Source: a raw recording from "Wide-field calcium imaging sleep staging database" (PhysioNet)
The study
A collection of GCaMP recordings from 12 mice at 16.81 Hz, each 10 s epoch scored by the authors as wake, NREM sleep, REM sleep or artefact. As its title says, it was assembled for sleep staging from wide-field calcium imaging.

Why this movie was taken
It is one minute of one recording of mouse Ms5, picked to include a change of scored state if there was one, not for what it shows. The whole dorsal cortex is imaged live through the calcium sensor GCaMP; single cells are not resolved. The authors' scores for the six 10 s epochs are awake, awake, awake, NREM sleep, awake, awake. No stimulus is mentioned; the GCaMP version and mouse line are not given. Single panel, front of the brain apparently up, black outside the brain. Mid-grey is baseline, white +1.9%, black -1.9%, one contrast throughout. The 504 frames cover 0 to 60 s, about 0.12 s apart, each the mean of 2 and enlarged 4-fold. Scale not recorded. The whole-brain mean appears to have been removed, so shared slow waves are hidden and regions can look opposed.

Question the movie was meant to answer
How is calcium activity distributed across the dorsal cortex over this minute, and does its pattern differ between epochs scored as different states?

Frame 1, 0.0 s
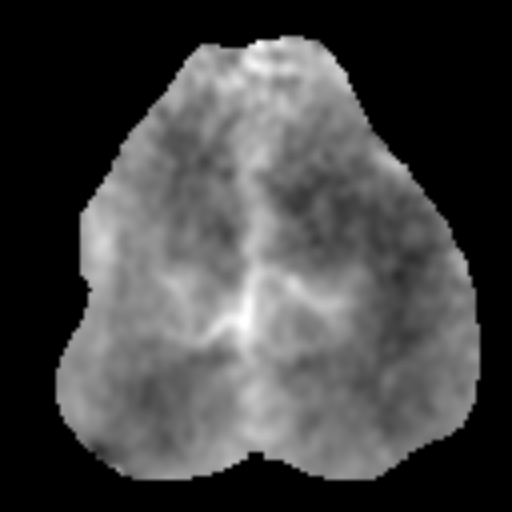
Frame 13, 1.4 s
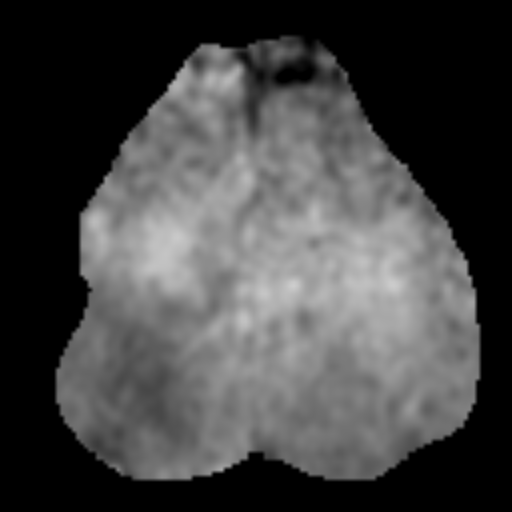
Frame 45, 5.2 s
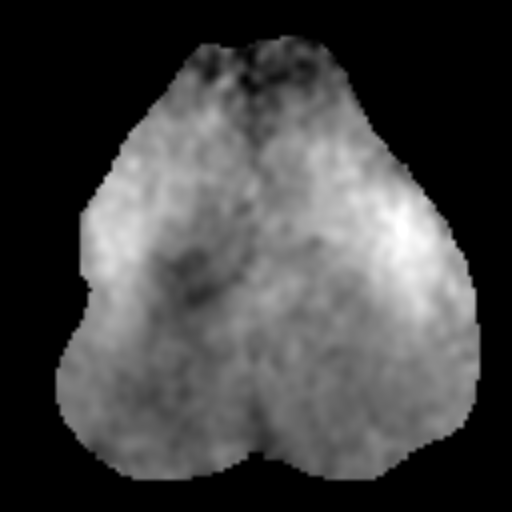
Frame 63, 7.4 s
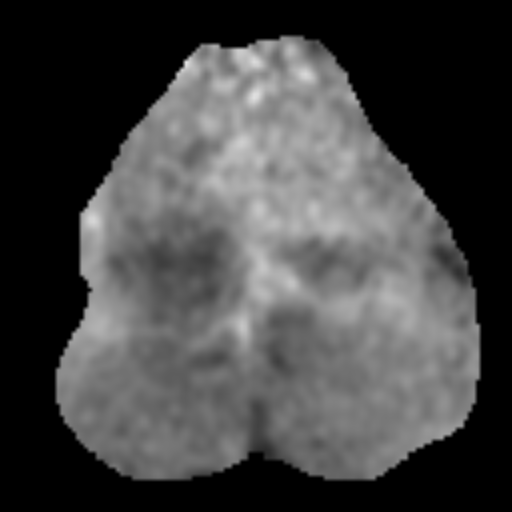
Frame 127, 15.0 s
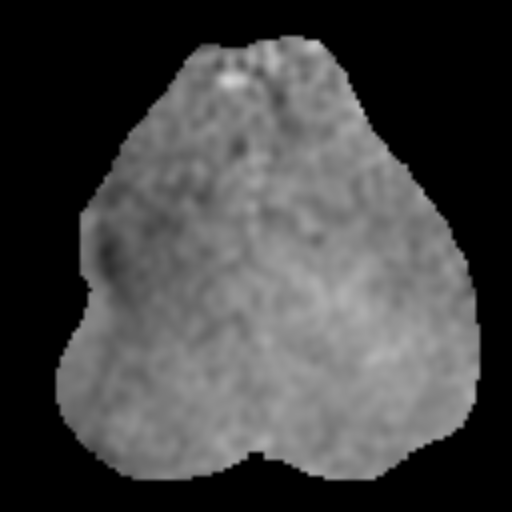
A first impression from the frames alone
The sinus may give an inverted readout of the removed whole-brain signal. Seen: the midline sinus repeatedly flips polarity. It is bright at 0.0, 10.3, 18.7, 37.2, 47.0, 51.3 and 57.0 s and dark at 20.5 and 34.1 s, with only its back end dark at 41.0 s. Earlier measurement: it is low at sensorimotor surges and higher about 3 s later. Established: subtracting one mean from all pixels adds an inverted copy of it to any pixel with little signal of its own. Inference: the flips may mark hidden global calcium swings, high when the sinus is dark and low when it is bright. If so, some nearly flat maps (dark back sinus at 41.0 s) hide shared activation and others (18.7 s) a shared trough, so part of the slow-wave information needed for sleep staging could be recovered. Caveats: blood, motion and scattered light from cortex also affect the sinus, and not all veins agree.

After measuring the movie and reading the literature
Midline brain vein flips; its meaning is untested
In all six videos checked, the front and back of the large vein along the middle of the mouse brain share a brightness signal not seen in most strips of cortex, but blood, movement or data processing could each make it, and whether it reveals the removed whole-brain signal could not be tested.

Whether the sinus reports the removed whole-brain signal was not tested, because neither that signal nor the unprocessed recording is available.

What is seen is real. In this movie the rear sinus is bright at all seven named times and dark at all three (frames), while the brain average is flat to about 0.01%. The sinus also changes sign against its flanks, a comparison that a subtracted mean cannot alter.

Raw front and rear traces agree poorly in the main movie (r=0.19), and at 34.1 and 41.0 s only the rear is dark. I first took this as evidence against a common signal. A further test changed that: with the flanking cortex removed, front and rear sinus correlate in 6 of 6 movies (slow r=0.58-0.89; 0.5-2 Hz 0.31-0.76), more than off-midline strips in each movie and band. So there is a shared midline signal, overlaid by local cortex.

Its cause is open. Venous blood, movement or an inverted copy of the mean could each be shared along a sinus. For a copy: it includes faster frequencies, side veins often share its sign, rear sinus opposes sensorimotor surges beyond its flank in 5 of 6 movies, and its 0.5-2 Hz power is 1.98-fold higher in this movie's NREM epoch, though 1.02-1.25 in four others and 0.56 in Ms9. Against: slow power shows no consistent NREM change (0.35 to 10.24); the lateral rims go the other way in 4 of 6, though rims contain cortex; the rebound near 3 s appears in 0 of 5 other movies, four of which have a positive peak 1.2-1.8 s before surges; in Ms9 the wake epoch, with abrupt jumps, is strongest. Injection excludes an NREM-only copy of about 0.2% in 12 of 12 traces, but not smaller or state-independent copies.

The premise may also fail. The same laboratory describes regressing the mean from each pixel (PMC5648115); that leaves no linear copy over the fitted run. The record does not say which was done, so this is inference.

Large midline veins lose haemoglobin early in locomotion (PMC11931294), and NREM raises blood volume (PMC7758068, abstract), so a vascular cause is ordinary. Distortion by global-signal removal is well known (PMC5489207). What remains new is only the untested proposal to read the removed signal back from the vein. Ten searches found no such report, which is weak evidence. The test is correlation in unprocessed recordings, with reflectance channels.

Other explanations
1. Inverted copy of a subtracted mean: about 20-25% as the dominant cause. For: the 'against' list above. Against: slow shared power NREM/other is inconsistent (0.35, 10.24, 0.72, 0.76, 1.31, 1.21 for main, Ms5_fc10, Ms5_fc9, Ms4, Ms9, Ms11); opposite rims in 4 of 6. Injecting 0.2% SD inverted noise at 0.5-2 Hz into NREM epochs only, 200 draws, gives NREM/other ratios whose 5th percentiles are 2.3-31, above the observed 0.34-1.61 in 12 of 12 traces (6 movies x 2 halves). This excludes only an NREM-only excess of about 0.2%; smaller copies, or copies equal in wake, stay open. It assumes independence of the existing trace.
2. Mean removed by per-pixel REGRESSION. A paper from the same laboratory states this (PMC5648115). Then no linear copy is left over the regression window. Inference, about 70%; the record is silent and a flat mean fits both.
3. Blood volume or imperfect haemoglobin correction: plausible, untested; the same paper mentions possible over-correction.
4. Motion: likely in Ms9, untested elsewhere. Left-right antisymmetric signal is 0.163 against sinus 0.448 SD in main, r=-0.36, so sideways motion is not the main slow term; vertical motion untested.
5. Pixel noise or display: does not explain a front-rear shared signal in 6 of 6 movies.

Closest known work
Nearest opened: PMC5648115 (opened in passages). Same: lab and wide-field GCaMP, removed global signal. Differs: regresses it, no sinus readout, no sleep. Left as new: only the untested idea of reading the removed signal back from the sinus.
PMC5489207 (opened in passages). Same: removing the global signal forces whole-brain coefficients to average zero, and global signal relates to vigilance. Differs: human fMRI, no vein.
PMC11931294 (opened in passages). Same: behaviour-linked optical change in large midline veins. Differs: haemoglobin, locomotion, no GCaMP or sleep.
PMC13563530 (opened in passages). Same: global regression may hide an effect. Differs: age, no vein readout.
PMC7758068 (not opened, abstract): NREM and REM raise blood volume, NREM enlarges slow blood oscillations.
PMC3709423 (not opened, abstract): regression introduces negative values.

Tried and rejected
My first reading, that the front and rear sinus carry unrelated signals, was rejected: a check shows a shared part in 6 of 6 once flanks are removed. Raw sinus NREM/other power at 0.5-2 Hz, in order main, Ms5_fc10, Ms5_fc9, Ms4, Ms9, Ms11: front 1.41, 1.06, 1.47, 1.56, 0.51, 0.84; rear 0.85, 1.87, 0.85, 1.00, 0.28, 1.02; cortex pixels 0.98-1.34. Front is above 1 in 4 of 6, both halves clearly above 1 in none; Ms5_fc10 compares NREM with REM, not wake, and movies have only 1-5 NREM epochs. Weak cortical rise (0.98-1.34) means the retained maps are no strong positive control for NREM; the injection is. Processing could produce the signal: mean removal, haemoglobin correction and pair averaging all alter it, and averaging limits it to 4.2 Hz with possible aliasing. The saturating front-end flashes were left out. Flank removal can itself add shared terms; off-midline strips treated the same way reach 0.43-0.68 in three movies (slow band), below the sinus.

